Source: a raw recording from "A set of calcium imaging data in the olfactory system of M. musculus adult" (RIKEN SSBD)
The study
In vivo two-photon GCaMP imaging of sensory neurons, their axon terminals in olfactory bulb glomeruli, and mitral/tufted cells, comparing activity during nasal airflow (natural breathing, artificial sniffing or continuous flow) and during odors at several dilutions.

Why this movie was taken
It is one recording of many, not chosen for what it shows and possibly uneventful. It films mitral/tufted cells in a living mouse (dendrites in glomeruli, inferred) with valeraldehyde 1:100000 and periodic airflow, one artificial sniff per 0.6 s. Odor, dilution and airflow are inferred, mainly from labels; a continuous-airflow counterpart exists and the file name does not separate the two. Both panels show the same 509 x 24 µm strip (0.66 µm per pixel, enlarged 3x). Top: GCaMP fluorescence in gray, lightly smoothed. Bottom: dF/F against the mean of 41-46 s, 4 µm blur: black no change, red +30%, yellow +80%, white +150% or more, blue -25%, cyan -50%. 188 frames, 0.106 s apart, each the mean of 3 scans, cover 41.0-60.8 s of a 315 s recording. Stimulus times were not recorded; the first of six odor presentations is inferred at about 48 s from other trials. No motion or bleaching correction; detector offset not subtracted.

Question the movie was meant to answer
Does fluorescence along the strip change with the airflow or around the inferred odor onset, and if so where, when and in which direction?

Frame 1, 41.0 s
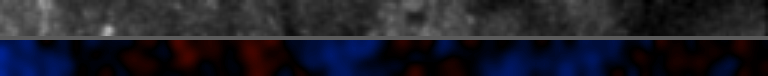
Mitral and tufted cells, the output neurons of the olfactory bulb, are caught here with parts of the strip slightly below and parts slightly above their mean. Each cell normally sends an apical dendrite into one glomerulus, where its tuft receives glutamate from sensory axons that share one odorant receptor. Periglomerular and short-axon cells shape that input, largely by inhibition. GCaMP brightens as calcium enters during depolarization and spiking, so it smooths and delays the activity of each sniff. Airflow is thought to excite some sensory neurons even without odor, partly by mechanosensation (PMC7378796), so each artificial sniff could drive these cells. The experiment asks how that rhythm combines with dilute valeraldehyde, which may excite some glomeruli and suppress others.

The resting fluorescence is a mottled neuropil, probably interwoven tufts, with a small bright spot that could be a soma or thick dendrite and a dark gap that may be a vessel or unlabelled cell. Three patches, roughly 50 to 95 µm wide, sit about 5-7% below their 41-46 s mean, while areas between them are near or slightly above it. That width fits mouse glomeruli, whose median diameter is about 78 µm (PMC12686850). One frame cannot say whether these patches differ in activity, in their moment within a shared sniff cycle, or only by noise or slight tissue movement.

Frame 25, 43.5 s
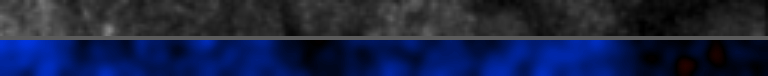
The mitral and tufted cells are rising and falling together before any inferred odor, as expected if each artificial sniff drives them. Troughs recur at 41.1, 41.7, 42.3, 42.9 and 43.5 s, which is one per 0.6 s. Calcium in most of the strip swings about 10% above and below its mean, the end patch about 20%, and the current frame catches a common trough. In the same field under continuous airflow this rhythm is absent, so the pulses of air, rather than the animal's own breathing, probably set it.

The patches are almost in step. The end patch, which swings most, leads the rest by only about 0.05 s, half a frame, so it is already falling while its broad neighbor is still raised. Earlier or stronger receptor input could produce this. The unit beside the dark gap and the dim end swing least, although the dim end's unsubtracted detector offset makes its changes look smaller than they are.

Structures stay in place to within a micrometer, so sideways movement does not explain the rhythm. The bright spot and dark gap look softer at troughs, largely because the tissue is dimmer. A small pulse-linked focus change remains possible.

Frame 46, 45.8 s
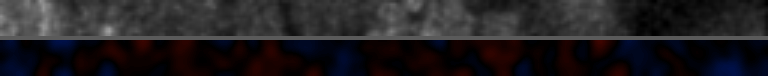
The mitral and tufted cells keep cycling around a steady level, with troughs at 44.1, 44.7 and 45.3 s. From the 43.5 s trough, the end patch is about 12% above its mean at 44.3 s while most of the strip is only neutral, so it again leads slightly. Nearly everything is raised at 45.0 s, and the strip is back near its mean by 45.8 s.

The unit about 50 µm wide beside the dark gap departs from its neighbors. It is about 6% up at 44.6 s while the tissue across the gap is about 5% down, and at 45.0 s it is near its mean while that tissue is nearly 20% up. These are single cycles. Its airflow swing is small, about 4% either way, so fluctuations of its own easily pull it out of step. Weaker airflow drive in a separate glomerulus explains this better than a different sniff phase. Part of the 45.0 s rise across the gap comes from a thin oblique process, perhaps a dendrite, that brightens there.

The dim end also rises about 5% at 45.0 s, so that peak is strip-wide. It could be a stronger sniff response or a brief focus change. No sustained change precedes the inferred odor.

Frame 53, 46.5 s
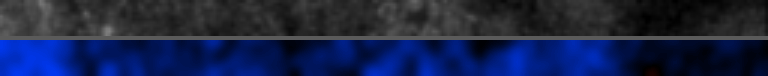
The mitral and tufted cells go through one complete airflow cycle, with troughs at about 45.9-46.0 s and again at 46.5 s, which fits one sniff per 0.6 s. The end patch leads again, crossing above its mean at 46.1 s while most of the strip is still slightly below its own, and cresting about 16% up at 46.2 s. Most other tissue peaks at 46.3 s, 6-8% up, then falls into the present trough, about 10-14% below the mean and about 20% in the end patch.

The roughly 50 µm unit beside the dark gap stays about 2% below its mean while both neighbors peak, then joins the trough more weakly. This fits a glomerulus with weaker airflow input or stronger local inhibition.

The fall from peak to trough takes about two frames, 0.2 s. In vivo decay times near 150 ms are reported for GCaMP6f (PMC7378796), so calcium could fall this fast, although the variant used here is unknown. Structures stay in place, and a slight softening at 46.5 s leaves room for only a modest focus contribution. This trough precedes the inferred odor and need not be odor suppression.

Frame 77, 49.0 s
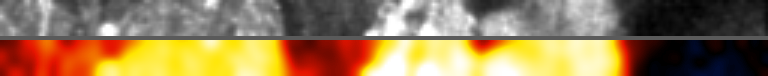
The mitral and tufted cells switch from modest airflow swings to a strong, selective excitation, probably their first response to valeraldehyde. Calcium keeps its usual cycle through 48.8 s, with most of the strip only 6-10% up at 48.6 s and in an ordinary trough at 48.8 s. One frame later, at 48.9 s, the unit bordering the dim end has jumped nearly 70% and the central unit nearly 50%, while the region nearer the end patch has risen only about 15%. By 49.0 s all three average about 100-125% above their mean, and parts exceed 150%.

The excitation therefore starts at the unit bordering the dim end and appears in the far region about 0.1 s later. In other recordings, onset latency differs between glomeruli over about 150 ms (PMC6397951), so receptor input probably sets this order. The sharp borders point to glomerular units, and the wider, 165 µm region spans at least two.

The roughly 50 µm unit between the odor regions rises only about 20%, perhaps partly from its neighbors' scattered light, and the dim end stays flat. Structures hold their place, so motion cannot explain this. The end patch, which swung most with airflow, gains about 30%, well below the main regions but above its usual peak.

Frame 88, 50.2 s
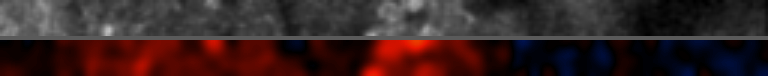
The mitral and tufted cells fire two large bursts about 0.6 s apart, at 49.15 s and 49.7-49.8 s, with a partial fall between them at 49.5 s. The spacing equals the sniff cycle. However, the same units give a similar pair of bursts 0.6 s apart in the same field under continuous airflow, so the odor itself may have been delivered in pulses. The double peak does not show that sniffs shape the odor response.

All three strongly driven units crest at 49.15 s, at about 120% in the unit bordering the dim end and 140-145% in the central unit and the region nearer the end patch. The border unit falls first. In the second burst it peaks at 49.7 s and the other two at 49.8 s, so it again leads by about 0.1 s. Earlier receptor input or faster inhibition could set this order. The end patch reaches about 30% with each burst and dips about 10-14% below its mean at 49.5 and 50.1 s, as in ordinary troughs, so odor suppression is not established there.

By 50.2 s the border unit is at its mean, while the central unit and the region nearer the end patch keep about 16% and 12%. The border unit's signal had been falling by roughly a third to two thirds per frame, so its calcium clears within a few tenths of a second. The indicator can therefore follow sniffs at this rate.

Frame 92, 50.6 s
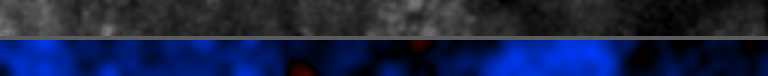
The mitral and tufted cells are losing their odor response, and one unit that had been strongly excited now falls well below its baseline. The end patch still follows the airflow, peaking about 17% up at 50.3 s, then dropping to 17% below its mean by 50.6 s. The central unit instead decays steadily from 16% above its mean to slightly below it without a new peak, which fits real response decay.

The roughly 90 µm unit bordering the dim end misses this sniff's rise and declines continuously, from near its mean at 50.2 s to about 20% below at 50.6 s, deeper than any of its earlier troughs. Its sharp border and distinct timing make focus shift unlikely. After the excitation, periglomerular or granule-cell inhibition may hold these cells down. Reduced glutamate input is at least as plausible, because in other recordings suppressed mitral/tufted calcium nearly always came with suppressed glutamate signals (PMC8059884). An intrinsic pause after strong firing is also possible. This unit is the best candidate so far for odor-related suppression, but the low needs to outlast this trough.

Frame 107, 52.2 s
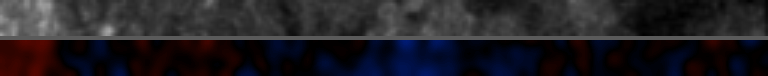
The mitral and tufted cells return to the airflow rhythm, while the unit bordering the dim end stays suppressed and recovers step by step. The end patch peaks at 51.0, 51.6 and 52.1 s, each about 10% up, with troughs near 20% below, keeping the 0.6 s spacing.

The border unit still follows the sniffs, but weakly and from a lowered level. It rises only from 21% to 14% below its mean at 51.1 s, falls to 20% below, reaches 8% below at 51.7 s, and nears baseline only at 52.2 s. Averaged over successive cycles it sits about 17, 13 and 10% low, while its swing grows from 7 to about 17%, compared with 23% before the odor. Before the odor its cycle average never strayed more than about 2%. Both its level and its airflow drive are therefore reduced after the odor, which strengthens the case for odor-related suppression. Inhibition, reduced sensory input and slow recovery from strong firing remain possible. A smaller, shorter dip follows the odor in the same unit under continuous airflow, so the low is not just an airflow trough.

The central unit and the region nearer the end patch also run a few percent low. The 50 µm unit beside the dark gap is about 4% up at 51.1-51.2 s while its neighbors fall.

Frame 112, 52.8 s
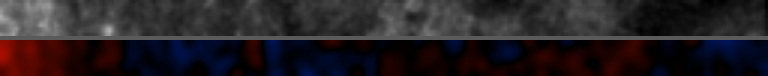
The mitral and tufted cells complete another airflow cycle, and the unit bordering the dim end nearly rejoins it. The end patch falls to 17% below its mean at 52.4 s, then leads again, crossing above its mean at 52.6 s and reaching about 11% by 52.8 s. The border unit reaches its low at 52.5 s, about 18% down, and is still 10% down at 52.6 s, but is slightly raised by 52.8 s.

Whatever held this unit down has therefore eased enough for sniff-driven input to lift its cells above the mean again. Its latest low is nearly as deep as the one at 50.6 s, so depth of a single trough does not show suppression. The stronger evidence is the lowered cycle average and the weakened rises since 50.6 s, and these are now shrinking. The central unit climbs from about 13% below its mean to slightly above it, so its dip at 52.2 s was transient. Structures stay in place through the trough, so sideways movement does not explain it.

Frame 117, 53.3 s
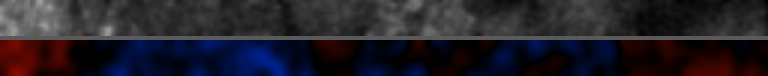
The mitral and tufted cells run through another airflow cycle, with no renewed odor-sized excitation. The end patch falls from about 11% above its mean at 52.8 s to 22% below at 53.1 s, then rebounds to 10% above by 53.3 s. Its trough comes about 0.6 s after the last one. The unit bordering the dim end drops with it, to 16% below, and is back near its mean by 53.3 s. Its swing is again close to its size before the odor, so its suppression has largely worn off, although its average over the cycle is still several percent low.

Units still recover unevenly. The unit beside the dark gap is almost at its mean by 53.2 s, after a trough of only 6%, while tissue across the gap is still about 9% down at 53.3 s. The dim end is 3% up at 53.2-53.3 s, locally up to about 10%, when most of the strip is low. That could be a small local event, but its weak baseline signal makes noise as likely.

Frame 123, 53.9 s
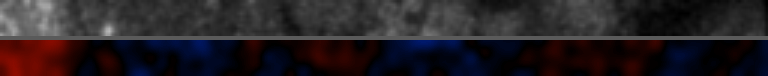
The mitral and tufted cells complete another airflow cycle, with no sign that the odor excitation is returning. The end patch peaks about 16% above its mean at 53.4 s, falls to 18% below by 53.7 s, and is back some 13% up by 53.9 s. That puts the trough about 0.6 s after the last one, as expected for one sniff.

The unit beside the dark gap again moves least. It slips gradually to about 8% below its mean by 53.6 s, while neighbors fall 13-16%, and is slightly raised at 53.9 s. This fits weak airflow drive to its glomerulus. Changes this small do not show a sniff phase of its own.

The unit bordering the dim end is 4-6% up at 53.4-53.5 s, then drops to 15% below its mean behind the same sharp border seen at 50.6 s, and recovers fully by 53.9 s. That border therefore also marks ordinary troughs. The earlier low differed in lasting several sniffs with weakened rises.

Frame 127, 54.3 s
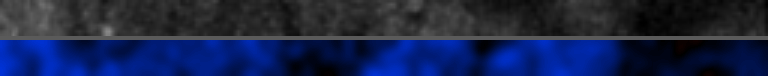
The mitral and tufted cells finish another airflow cycle with no remaining excitation from the odor. Most of the strip is near or slightly above its mean at 54.0 s, then falls together into a trough at 54.2-54.3 s, about 0.6 s after the last one. The end patch leads the swing again, going from about 9% above its mean to 18% below in two frames. Calcium in this strip fell at least as steeply after the odor bursts, so the drop does not require a focus change.

The unit beside the dark gap stays near its mean at 54.2 s while tissue directly across the gap is about 10% down, and it dips only 5% by 54.3 s. A uniform focus shift would not spare one glomerulus-sized unit, so weaker airflow input or different local inhibition probably limits its swing.

The unit bordering the dim end rises about 4% with this sniff before dropping 15%, so its earlier missed rises have not returned.

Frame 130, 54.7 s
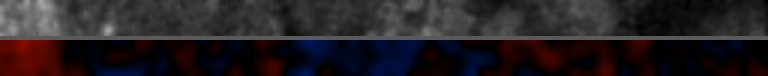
The mitral and tufted cells begin the next airflow cycle, and the end patch again responds first and most strongly. It goes from 16% below its mean to 8% above it by 54.4 s, while most of the strip is still about 4-7% down. It peaks near 19% up at 54.6 s, one sniff after the 54.0 s rise. Fine structure is already sharp again at 54.4 s, but the patch's continued rise, larger than in its neighbors, probably reflects sniff-driven calcium entry.

The unit bordering the dim end recovers from 15% below to about 4% above its mean at 54.6-54.7 s, with no missed rise.

The unit beside the dark gap dipped little in the last trough and now rises little, sitting about 3% below its mean, while tissue across the gap is near its own. The difference is within the noise and does not establish a different sniff phase. The central unit also only approaches its mean, reaching about 2% below it. It has run several percent low on average since the odor response, so its slower recovery is probably that lowered level.

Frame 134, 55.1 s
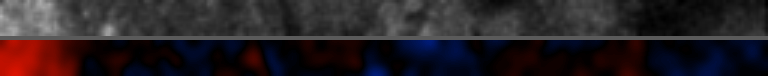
The mitral and tufted cells pass through one more airflow cycle, with a strip-wide trough at 54.9 s, about 0.6 s after the last one. The end patch again leads the recovery. It falls from about 11% above its mean to 19% below in two frames, is only 4% low by 55.0 s, and reaches 20% up by 55.1 s, while most other tissue only returns to baseline. The bright spot is already crisp at 55.0 s although most of the strip is still 7-10% low, so at least part of this lag is probably real calcium timing rather than focus.

The unit beside the dark gap joins this trough by about 10%, so it is not always spared. It is back near its mean by 55.1 s, while the adjoining central tissue stays a few percent down. The unit bordering the dim end drops about 15% and recovers normally, with no sign of renewed suppression.

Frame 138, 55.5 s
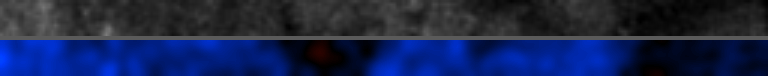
The mitral and tufted cells peak together and then drop into the next airflow trough, again largely sparing the unit beside the dark gap. Most tissue crests at or slightly above its mean at 55.2 s, when the unit bordering the dim end reaches about 9% up. By 55.5 s, about 0.6 s after the last trough, most of the strip is 11-15% down.

The end patch falls from 21% above its mean at 55.2 s to 18% below by 55.5 s, in steps of about 15% per frame. Calcium clearance and GCaMP decay can account for a decline at this rate, although the softening bright spot means a small focus contribution remains possible.

The unit beside the gap dips only about 3% at 55.4 s and is back near its mean while both neighbors are still falling. A uniform focus shift would not do this, so weaker airflow drive remains likely, even though the unit joined the 54.9 s trough. No odor-sized response returns.

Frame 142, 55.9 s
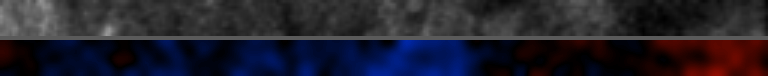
The mitral and tufted cells begin another airflow cycle, but those of the central unit rise only weakly. The end patch leads again, going from 18% below its mean to slightly above it by 55.6 s and about 13% up at 55.7-55.8 s. The unit bordering the dim end follows, reaching about 11% at 55.8 s. Between them, the central unit, about 70 µm wide, climbs only from 15% to 6% below its mean before falling back, with a sharp edge against its raised neighbor. Structures are crisp at 55.7-55.8 s, so the central unit probably has weaker sensory drive on this sniff or stronger local inhibition.

Its average over this cycle is about 10% low and its swing about half the size before the odor. It has stayed about 4-10% low since the odor response, whereas the end patch has returned to its mean. Adaptation, slow inhibition or drift could cause this. Weak single rises can therefore occur late, but the border unit's low after the odor was deeper and spanned several sniffs.

By 55.9 s the end patch is near its mean while the dim end is about 7-9% up, locally 15%. This rise lasts two frames and is the largest seen there, but it is brief and may be spontaneous.

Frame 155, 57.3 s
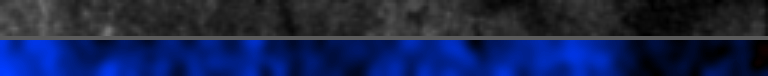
The mitral and tufted cells pass through two more airflow cycles, with no odor-sized response. Most of the strip is low at 56.1, 56.7 and 57.3 s, the spacing expected for one sniff per 0.6 s. The end patch again makes the largest swings, from 19% below its mean at 56.7 s to 18% above at 56.9 s, then back to 19% below by 57.3 s. At 56.9 s the neighboring tissue has only reached its mean although its structures are sharp, so the patch probably receives stronger and slightly earlier airflow-driven input.

The central unit returns to about its mean at 56.4 s, so its weak rise was temporary, although it still averages about 5% low over each cycle. The unit beside the dark gap dips about half as far as its neighbors in each trough, as expected for weak airflow drive.

The dim end was raised at 55.9 s but is near its mean at 57.1 s, two cycles later. That rise did not recur, so it was more likely spontaneous activity or noise than a regular response to the sniff.

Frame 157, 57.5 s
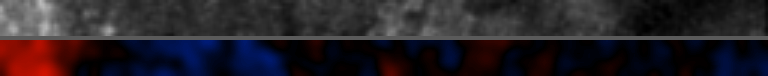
The mitral and tufted cells start the next airflow cycle, and those of the end patch again respond first and most strongly. Their calcium signal climbs from 19% below its mean to slightly above it in one frame, then reaches about 18% up by 57.5 s. Fine structure is already crisp at 57.4 s, when most other tissue is still about 5-11% low. Refocusing may therefore help the first jump, but the further rise probably reflects sniff-driven calcium entry.

The other units recover unevenly. The central unit and the unit bordering the dim end are back at their means by 57.5 s, so neither misses this recovery. Tissue between the end patch and the dark gap remains about 5-7% down, with its low signal ending close to the gap. That region, like the central unit, has run a few percent low on average since the odor response, so the step at the gap probably marks the edge of a glomerulus with a lowered level as much as one with a later rise. The dim end shows no clear rise.

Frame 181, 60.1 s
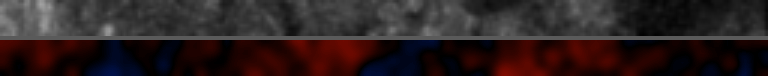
The mitral and tufted cells keep following the airflow, and no odor-sized excitation returns through 60.1 s, about 11 s after the first response. Troughs recur at 57.8-57.9, 58.5, 59.1 and 59.6 s, one per 0.6 s. At 59.2 s the end patch is already about 6% above its mean while most other tissue is 4-9% down, so its cells again respond earliest.

The unit beside the dark gap dips 7-8% in the troughs near 57.8, 58.5 and 59.1 s and only about 3% at 59.6 s, then reaches 10% up at 60.1 s, when the end patch is only 5% raised and the adjoining central tissue is at its mean. This rise is stronger than the unit's other airflow peaks since the odor. It also shows brief rises of about 10-15% in the same field without air pulses, so a spontaneous event is likelier than a regular late sniff phase.

The unit bordering the dim end rises 14% at 58.8 s, as much as before the odor, so its suppression has not lasted. The bright spot softens at 59.6 s, so focus may add slightly to that trough.

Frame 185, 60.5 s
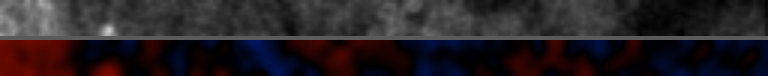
The mitral and tufted cells pass through another airflow trough, but those beside the dark gap stay active into it. That unit falls only gradually, from 10% above its mean at 60.1 s to 6% at 60.2 s and near its mean at 60.3 s, when most of the strip is 11-15% down. At 60.2 s it is still clearly raised while tissue on both sides is already low. A uniform focus shift would not do this. Its cells probably fired on their own or received a stronger input on this sniff, and their calcium outlasts that of their neighbors. In earlier cycles this unit simply swung less, so a fixed later phase is not needed.

The end patch again swings most, from 22% below its mean at 60.3 s to nearly baseline at 60.4 s and 11% up at 60.5 s. The unit bordering the dim end is still 11% low at 60.4 s, although the bright spot has sharpened, and returns to its mean only at 60.5 s. This lag probably reflects calcium timing. The softened image at 60.3 s suggests focus adds to the trough itself. No odor-sized response returns.

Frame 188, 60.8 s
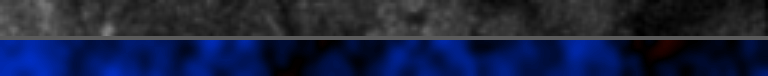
The mitral and tufted cells finish the recording still following the airflow, with one more shared rise and a fall that is still under way, or just at its trough, about 0.5 s after the last one. The end patch peaks about 15% above its mean at 60.6 s, when the unit bordering the dim end reaches 11%. The patch is at its mean at 60.7 s, while the border unit remains slightly raised, and by 60.8 s they are 15% and 9% low. This small lag suggests earlier drive of the end patch or slower calcium clearance in the border unit.

A narrow oblique band on one side of the dark gap goes from low at 60.5 s to about 15% up at 60.7 s, where a thin process lies. The process stays in place and brightened in the same way at 42.7 and 45.0 s and during the odor bursts. It is therefore probably a dendrite with calcium activity of its own rather than tissue shifting into view, and some sharp contrasts across the gap may come from it. The unit on the other side of the gap stays near its mean and dips only about 3%, as expected for weak airflow drive. No odor-sized response returns.

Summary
Mitral and tufted cells carry the olfactory bulb's output. Their tufts receive glutamate from sensory axons in glomeruli, where local interneurons shape timing and strength. GCaMP reports the resulting calcium entry. Before the inferred odor, most of the strip rose and fell about 10% around its mean every 0.6 s, as expected for one artificial sniff per cycle. The end patch swung about 20% and led by only about 0.05 s. The same field under continuous airflow lacks this rhythm.

At 48.9 s the unit bordering the dim end jumped first, then the central unit, then the region nearer the end patch. All peaked at 49.15 s, about 120-145% above their mean, probably because valeraldehyde excited selected glomeruli. A second burst followed at 49.7-49.8 s. A similar pair appears under continuous airflow, so the odor itself may have been pulsed. The border unit then fell to 20% below its mean. It averaged 17, 13 and 10% low over the next three cycles, with its airflow swing cut from 23 to 7% before recovering by about 53 s, while its average kept rising until about 55.5 s. Airflow cycles continued to 60.8 s without another odor-sized response.

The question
Yes, with limits. Fluorescence changes along most of the strip every 0.6 s, in both directions, before and long after the inferred odor. Near the inferred onset, the regions named above rise strongly from 48.9 to about 50.1 s, while the dim end stays flat. Both size and selectivity exceed the airflow swings.

The decrease in the border unit (50.4 to about 52.5 s) is good evidence of suppression after the odor. Its cycle average had varied by only about 2% before, and a smaller dip follows the odor under continuous airflow. The central unit and the region nearer the end patch also stay about 4-10% low afterward, which could be adaptation, slow inhibition or drift. The cause is not shown. In other recordings such calcium suppression usually accompanied reduced glutamate signals (PMC8059884).

Airflow and odor times were not recorded, and only one presentation is shown in each condition. Structures do not move sideways by more than about a micrometer. A small pulse-linked focus change may still deepen some troughs.

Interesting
1. The end patch swings most with airflow but gains only about 30% with odor here. Airflow and odor sensitivity may be separate properties of a glomerulus. Under continuous airflow the same patch gains nearly 60%, so ongoing airflow drive may instead mask or limit its odor response. Confidence is moderate for the difference, low for its cause. Compare odorless airflow at several pressures with a range of odors, using a calcium-insensitive reference label to measure motion.

2. The unit beside the dark gap swings only 3-4% with airflow, on average in near step with its neighbors, and shows brief rises of its own (43.2, 60.1 s). Weak airflow drive plus spontaneous activity explains it better than a different sniff phase. Confidence is moderate. Average many sniffs with recorded airflow, then block local inhibition.

3. The odor units start in order: bordering the dim end, then central, then nearer the end patch, over about 0.1 s. The order repeats under continuous airflow, so it probably reflects glomerulus-specific latency, as reported for juxtaglomerular cells (PMC6397951). Confidence is moderate from one presentation each. Repeat at several dilutions, and image sensory axon terminals in the same glomeruli.

